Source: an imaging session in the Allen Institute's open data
# A visual cortex neuron that goes quiet during long runs while its basal synapses get busier

Running usually makes the mouse's visual cortex more responsive. The neuron described here did the opposite. During long, fast runs it fired at about a quarter of its resting rate, and it nearly stopped answering drifting stripes. Ordinarily one would suppose that its excitatory input had dropped. But this recording also watched glutamate arriving on the cell's dendrites. That input rose near the cell body and held steady higher up.

Input and output even kept different time. The synapses followed what the mouse was doing at that moment, whereas the cell body stayed subdued for about ten seconds after a run had ended. This is one neuron in one mouse, seen through a few dozen of its thousands of synapses. It shows what a cortical cell can do, and cannot say how many cells do it.

## The cell and the experiment

The neuron lay 153 µm below the surface of primary visual cortex in a 16-week-old male mouse. Its depth and spiny dendrites suggest a pyramidal cell of layer 2/3. Such cells have basal dendrites around the cell body, which are thought to collect mainly local input and input from layer 4. They also have apical dendrites that climb toward the surface, where feedback from other areas arrives. Both trees drive a single output, which inhibitory neurons hold in check.

The cell carried two fluorescent sensors. A green one, iGluSnFR4f, reports glutamate released onto it and belongs to a family sensitive enough to detect single vesicles (Aggarwal and colleagues, Nature Methods, 2025). A red one, RCaMP3, reports calcium inside it. A fast two-photon microscope followed both at two depths for 65 minutes, with up to about 200 samples a second. Branches level with the cell body are taken to be basal, and those 59 µm deep to be apical.

The head-fixed mouse had no task and was free to run, which it did for 43% of the time, at a median 33 cm/s. It saw gratings drifting in eight directions, 20 times each, with grey screens in between. It also saw three film clips, shuffled versions of them, and a five-minute moving stripe pattern called zebra noise, five times each.

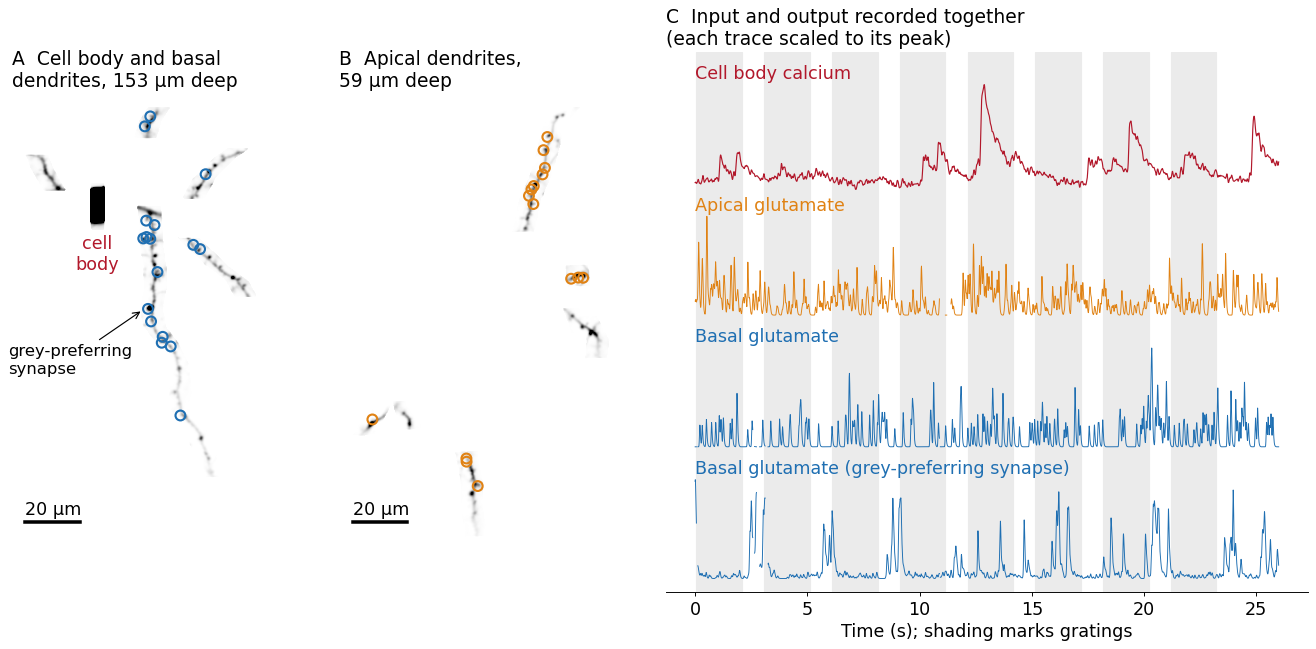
The circles mark 32 sites of glutamate release, 17 basal and 15 apical. Each is probably one synapse or a few close together. At 25 of them, strong release was followed by a local calcium rise that barely reached sites 3–10 µm away, as expected of working synapses on spines.

The cell body produced 507 abrupt calcium rises of at least 30%, called firing events here. Many were probably bursts, and some single spikes will have been missed. The largest events raised calcium at 29 of the 32 sites, which confirms that both sets of branches belong to this neuron. Apical calcium was 38% of basal calcium in small events and 83% in large ones, so bursts appear to carry news of firing to the top of the cell better than brief discharges do.

## Running lowers the output and raises the basal input

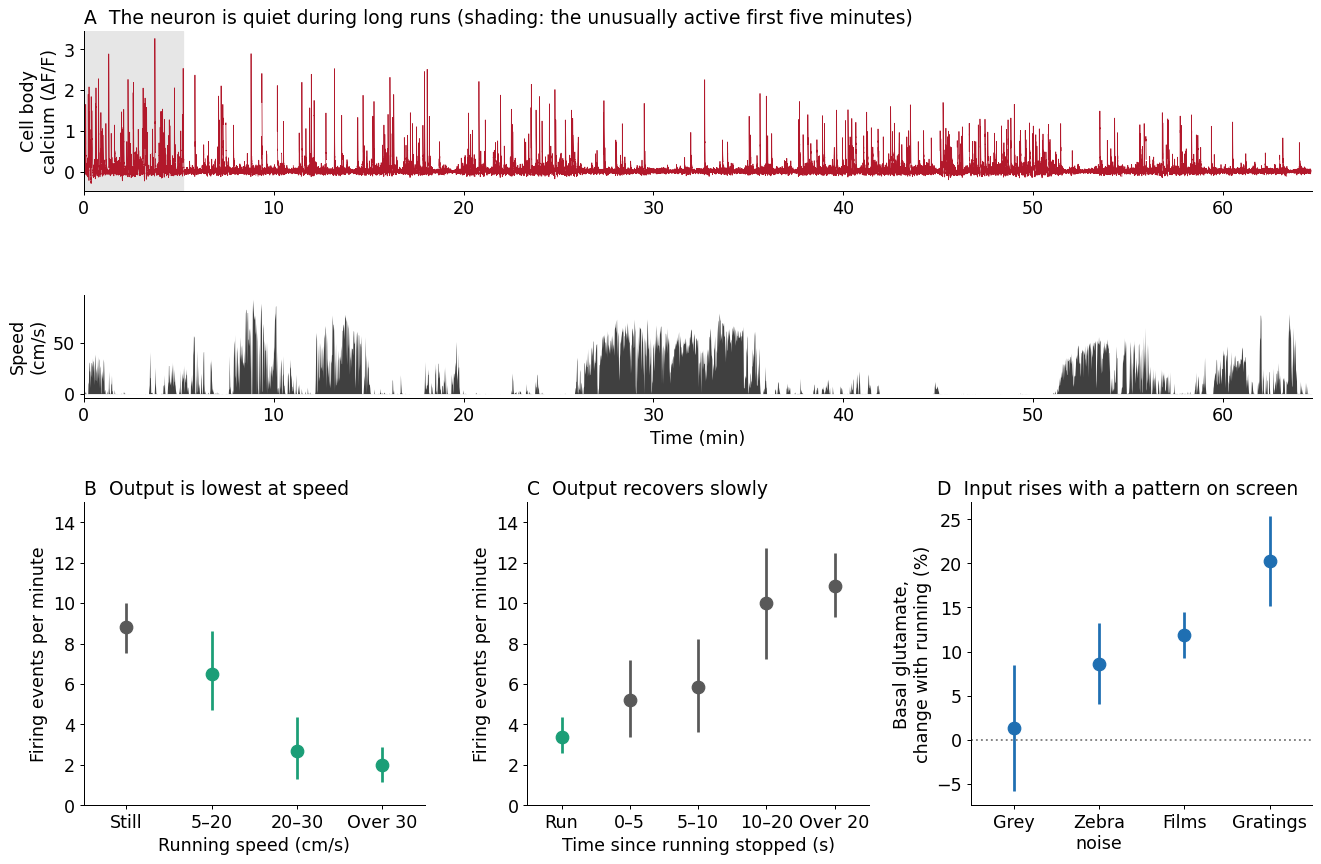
Leaving aside an unusual first five minutes, the neuron produced 8.8 events per minute while the mouse was still and 3.5 while it ran. That is a fall of 60% (95% interval 47–70%; the figure's bars are also 95% intervals). Above 30 cm/s the rate was only 2.0. The fall appeared in every quarter of the recording and with every kind of stimulus, including the grey screen.

Glutamate moved the other way. The basal signal rose by 11% during running, and the apical signal changed by less than 2%. Thirteen sites became reliably more active and two less so. The basal rise was 9–20% with a pattern on the screen and undetectable (1%) on grey, which suggests that running amplifies visual drive. Gratings gave the sharpest contrast. The neuron fired on 32 of 69 presentations when the mouse was still, but on only 6 of 79 when it ran, even though basal glutamate was 19% higher on the running trials.

A running mouse shakes its brain, but the cell did not simply slip out of focus. Its green brightness differed by about 1% between the two states, and its firing events were the same size in both. Calcium events in the apical branches, imaged separately, also became half as frequent. Dim spots beside the dendrites showed little or no rise in glutamate with running.

The first five minutes go against the pattern. The cell was then far more active, and if anything it fired more during running (about 25 events per minute) than during stillness (18). Including this period reduces the overall fall to about half. Later showings of the zebra noise that filled those minutes did not bring the high rate back. Novelty, early arousal and an effect of starting the laser are all possible causes.

In other work, running raises the average visual response of layer 2/3 excitatory cells. It also recruits all three main classes of inhibitory neuron during visual stimulation (Pakan and colleagues, eLife, 2016). A likely reading is that added inhibition outweighs added excitation in this particular cell. Inhibition was not measured, however, and excitation might have fallen on branches that were out of view.

## The suppression deepens with speed and outlasts the run

The cell stayed subdued after the mouse stopped. In the first 10 seconds of stillness it produced 5.5 events per minute, against 10.7 later on.

A run that followed a quiet spell hardly suppressed the cell. When the mouse had run for less than a quarter of the previous 20 seconds, the neuron produced 9.9 events per minute if the mouse was now still and 9.1 if it was now running. After nearly continuous running, and with the mouse still going, the rate was 2.4. But the fresh runs were also slow, at a median 10 cm/s against 42 cm/s for the long ones, so duration and speed are hard to separate.

Both seem to matter. Allowing for speed, the stimulus and the time in the session, 20 seconds of continuous running cut firing to 0.43 of its resting rate (interval 0.24–0.78). Running faster than 20 cm/s at that moment cut it by as much again (0.44, interval 0.25–0.76), while slower running had no effect of its own. The span of the memory is only loosely known, since histories of 5 to 20 seconds predicted firing about equally well.

Basal glutamate followed the moment more closely. Present running raised it by about 10%, whether slow or fast, and it did not fade as running went on. The cell's silence therefore does not appear to come from these synapses tiring during a long run.

Voltage imaging of whole cortical areas has found that running first depolarizes primary visual cortex and then hyperpolarizes it (Shimaoka, Harris and Carandini, Cell Reports, 2018). This neuron could be a single-cell instance of that sequence, with prompt excitation followed by a slower brake. The recording adds that firing is held down while basal glutamate is still elevated. Long-lasting inhibition or a neuromodulator acting on the cell's own conductances would both fit. So would a lingering state of arousal, which was not tracked here and for which running may be only a marker.

## At rest, the cell tends to fire after a lull

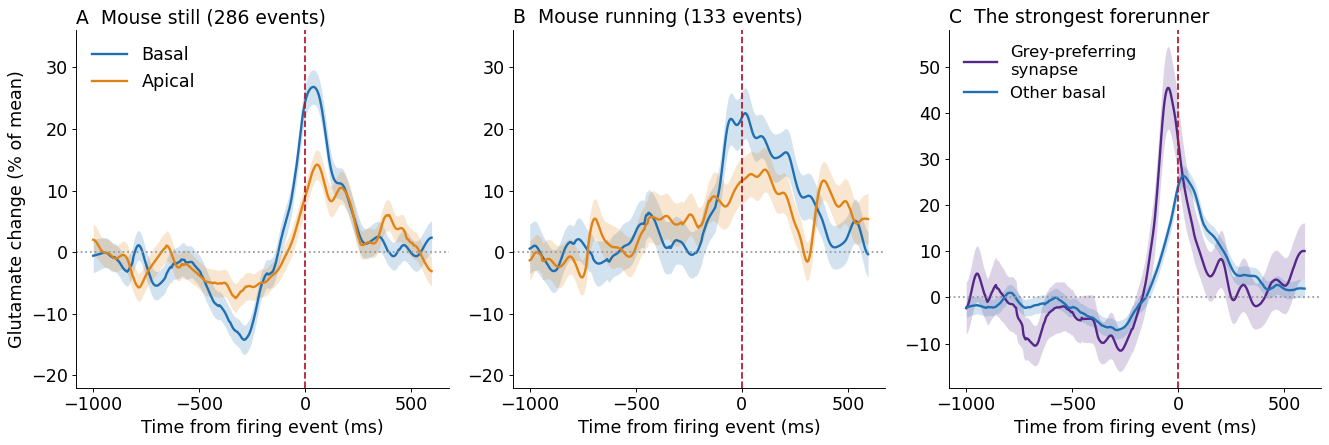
When the mouse was still, the average firing event had a two-part prelude. Between 450 and 200 ms beforehand, basal glutamate averaged 10% below its surrounding level, and apical glutamate 5% below. Basal input then climbed, averaging 23% above that level around the event itself. The lull was just as deep when the wheel was completely motionless, and when the cell had not fired recently. It also appeared in dim spots beside the dendrites while the cell body's brightness held steady, so it probably extends beyond this cell's own synapses.

The relation also held looking forward. At rest, the quietest quarter-seconds of basal input were followed 200 ms later by 14.8 events per minute, against 7.8 at other times. Firing was thus nearly twice as likely soon after a shortage of excitation.

During running no lull preceded the events, and the cell fired after a plain rise in input. Across both states, basal glutamate was already 11% up at 100–50 ms before the event, ahead of the main calcium rise. Apical glutamate was up only 3%. The basal rise led the apical one by about 40 ms, though that difference is within the uncertainty. Values from the event onward are less trustworthy, because some calcium light may leak into the glutamate signal.

Brief halts in the middle of a run also brought a lull, with basal glutamate dipping by about 11%. The neuron fired roughly twice as often as expected in the next 0.6 seconds, but this rests on about ten events and could be chance.

One plausible mechanism is that the surrounding network pauses briefly, inhibition subsides with it, and returning excitation gets a head start. Recovery of the cell's sodium channels during the pause could help. Either way, these 17 basal sites reveal only a tendency. Their lull and rise ranked a held-out firing moment above a silent one just 56% of the time, where chance is 50%.

## The inputs are weakly correlated, and still less so during running

The synapses did not fall into clear teams. Over tenths of a second, the correlation between two basal sites averaged 0.039 at rest and 0.021 during running. Apical pairs fell from 0.024 to 0.011. Basal and apical sites shared still less with each other. These values changed little once the repeatable response to each movie was set aside, so the shared part mostly reflects ongoing activity. Measurement noise makes all of them underestimates.

Being neighbours counted for little. Basal sites 3–10 µm apart correlated at 0.030, and those more than 30 µm apart at 0.026. Only the five pairs closer than 3 µm, whose light may overlap, reached about twice that. The common signal looks like a weak fluctuation spread across the tree, as might come from the surrounding network waxing and waning.

Deep lulls in basal input occupied 15% of still time and 6% of running time, mainly because running raised the average level. The overall size of the fluctuations in summed basal input was almost the same in both states. A cell that favours the end of a lull may therefore get fewer chances when the mouse runs. This cannot be the whole explanation for its silence, though, because outside the lulls it still fired twice as often at rest.

## Basal inputs pulse with the stripes, while the best-tuned apical inputs hold steady

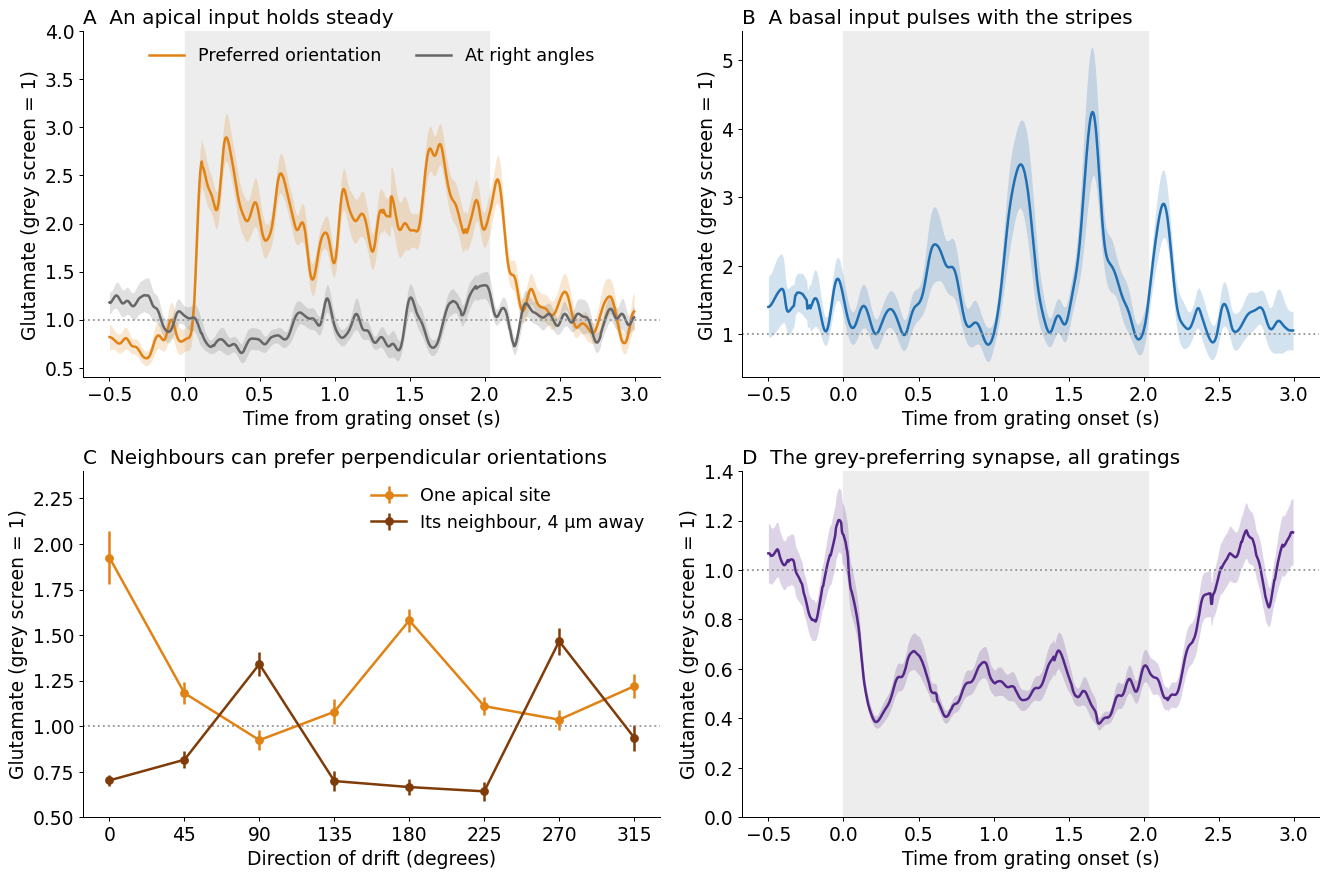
The gratings swept two stripes a second past any point on the screen. Fourteen of the 17 basal sites followed this rhythm, compared with 6 of the 15 apical sites. The basal sites also pulsed loosely in step with one another (p < 0.01), and the apical sites did not.

Four strongly tuned apical sites behaved quite differently. At their best direction, their signal stood at 1.5–2.2 times its grey-screen level and stayed raised throughout the grating. Their rhythmic ripple was at most a quarter of that rise. They reached half their response 75–195 ms after the grating appeared and lost half of it 120–145 ms after it vanished. The cell body was slower, with a first cluster of events at 0.3–0.6 seconds.

These two styles resemble the classical simple and complex cells of visual cortex. Simple cells care where the light and dark bars fall, and complex cells signal orientation wherever the bars are. A reasonable guess is that the basal branches here listen to simple-like cells viewing overlapping parts of the screen, while some apical synapses hear from a later stage. The axons were not identified, and only a few branches were sampled, so this may be a difference between branches rather than between whole trees.

The inputs did not agree on an orientation. Ten sites, six apical and four basal, distinguished among the gratings. Each kept its preferred orientation to within 10° between the two halves of the session, but the preferences were widely scattered. Two apical sites just 4 µm apart preferred perpendicular orientations. Neither tree's summed input was reliably tuned.

The neuron itself gave 23 of its 55 grating events to one oblique orientation, too few to establish a preference. Its strongest apical input favoured that orientation, but this may be coincidence. In other work, layer 2/3 cells kept their orientation tuning after the apical tuft was cut off (Park and colleagues, Nature Communications, 2019), so a well-tuned apical synapse need not set the cell's preference.

## The brightest basal synapse prefers a grey screen

The brightest basal site, about 40 µm from the cell body, was suppressed by the patterns meant to excite visual cortex. It produced 1.3 large glutamate transients per second on a grey screen, 0.34 during gratings and only 0.08 during zebra noise. Every grating direction reduced its average, though at the least suppressive one it still pulsed with each passing stripe. It was nearly silent in all five showings of the noise. The films left it fairly active, at about 1.0 per second.

Suppression was half complete 100 ms after a grating began. Recovery took about 310 ms to reach halfway and returned to the grey-screen rate without overshoot. The site was equally quiet during gratings whether the mouse ran or not. Its nearest neighbour on the branch was excited by gratings, which argues against a shared optical artefact.

This same site showed the largest rise of all 32 ahead of firing, 37% at 100–50 ms before an event, though it was not clearly ahead of the runners-up. The rise appeared during the films and their shuffled versions, and was not evident during zebra noise, when the site was mostly silent. Nor did it last: it was about 60% in the first half of the session and 15% in the second. Any influence on the output was modest. The cell fired within 200 ms of 3.6% of the site's large transients, against 2.0% at comparison times.

Neurons suppressed by contrast are a known minority in the visual system, and layer 2/3 holds many pyramidal cells that prefer weak contrast to strong (Millman and colleagues, eLife, 2020). The axon here may come from such a cell, perhaps one silenced by patterns that fill its surround. Whatever its source, a single dendrite receives excitation that signals the presence of stripes alongside excitation that signals their absence.

## The movies reach the synapses but barely time the output

Zebra noise evoked a repeatable time course at 30 of the 32 sites. The films did so at 20 sites and the shuffled films at 13. Single showings were noisy: the median correlation between repeats was 0.08, 0.03 and 0.015, respectively. Basal sites shared a small part of their response to the noise and the films, echoing their common rhythm with gratings. Apical sites shared none on average.

The cell body repeated itself weakly during zebra noise (0.03) and little or no better than chance during either kind of film. Just before its events in zebra noise, basal glutamate was about 10% above average on that showing. At the same moment of the movie on the other showings it was only about 1% above. The rise that preceded firing was therefore mostly particular to the occasion, perhaps because ongoing network activity decides which visual moments reach threshold.

Transitions had no special hold on the cell. Neither the ends of gratings nor the 34 movie starts brought a clear surge of firing.

## What this neuron suggests

The recording shows a cell whose sampled excitatory input is a poor guide to its output. Its synapses carry stable and varied visual signals, and the basal ones carry somewhat more during running. Its firing depends heavily on how fast and how recently the mouse has run and, more weakly, on whether input at rest has just paused.

The working guess is that a lingering brake, inhibitory or neuromodulatory, sets how readily this cell turns excitation into spikes. Recording its voltage during a long run would test that idea. The cell should hyperpolarize or become leakier while glutamate keeps arriving, and take about ten seconds to recover once the mouse stops.

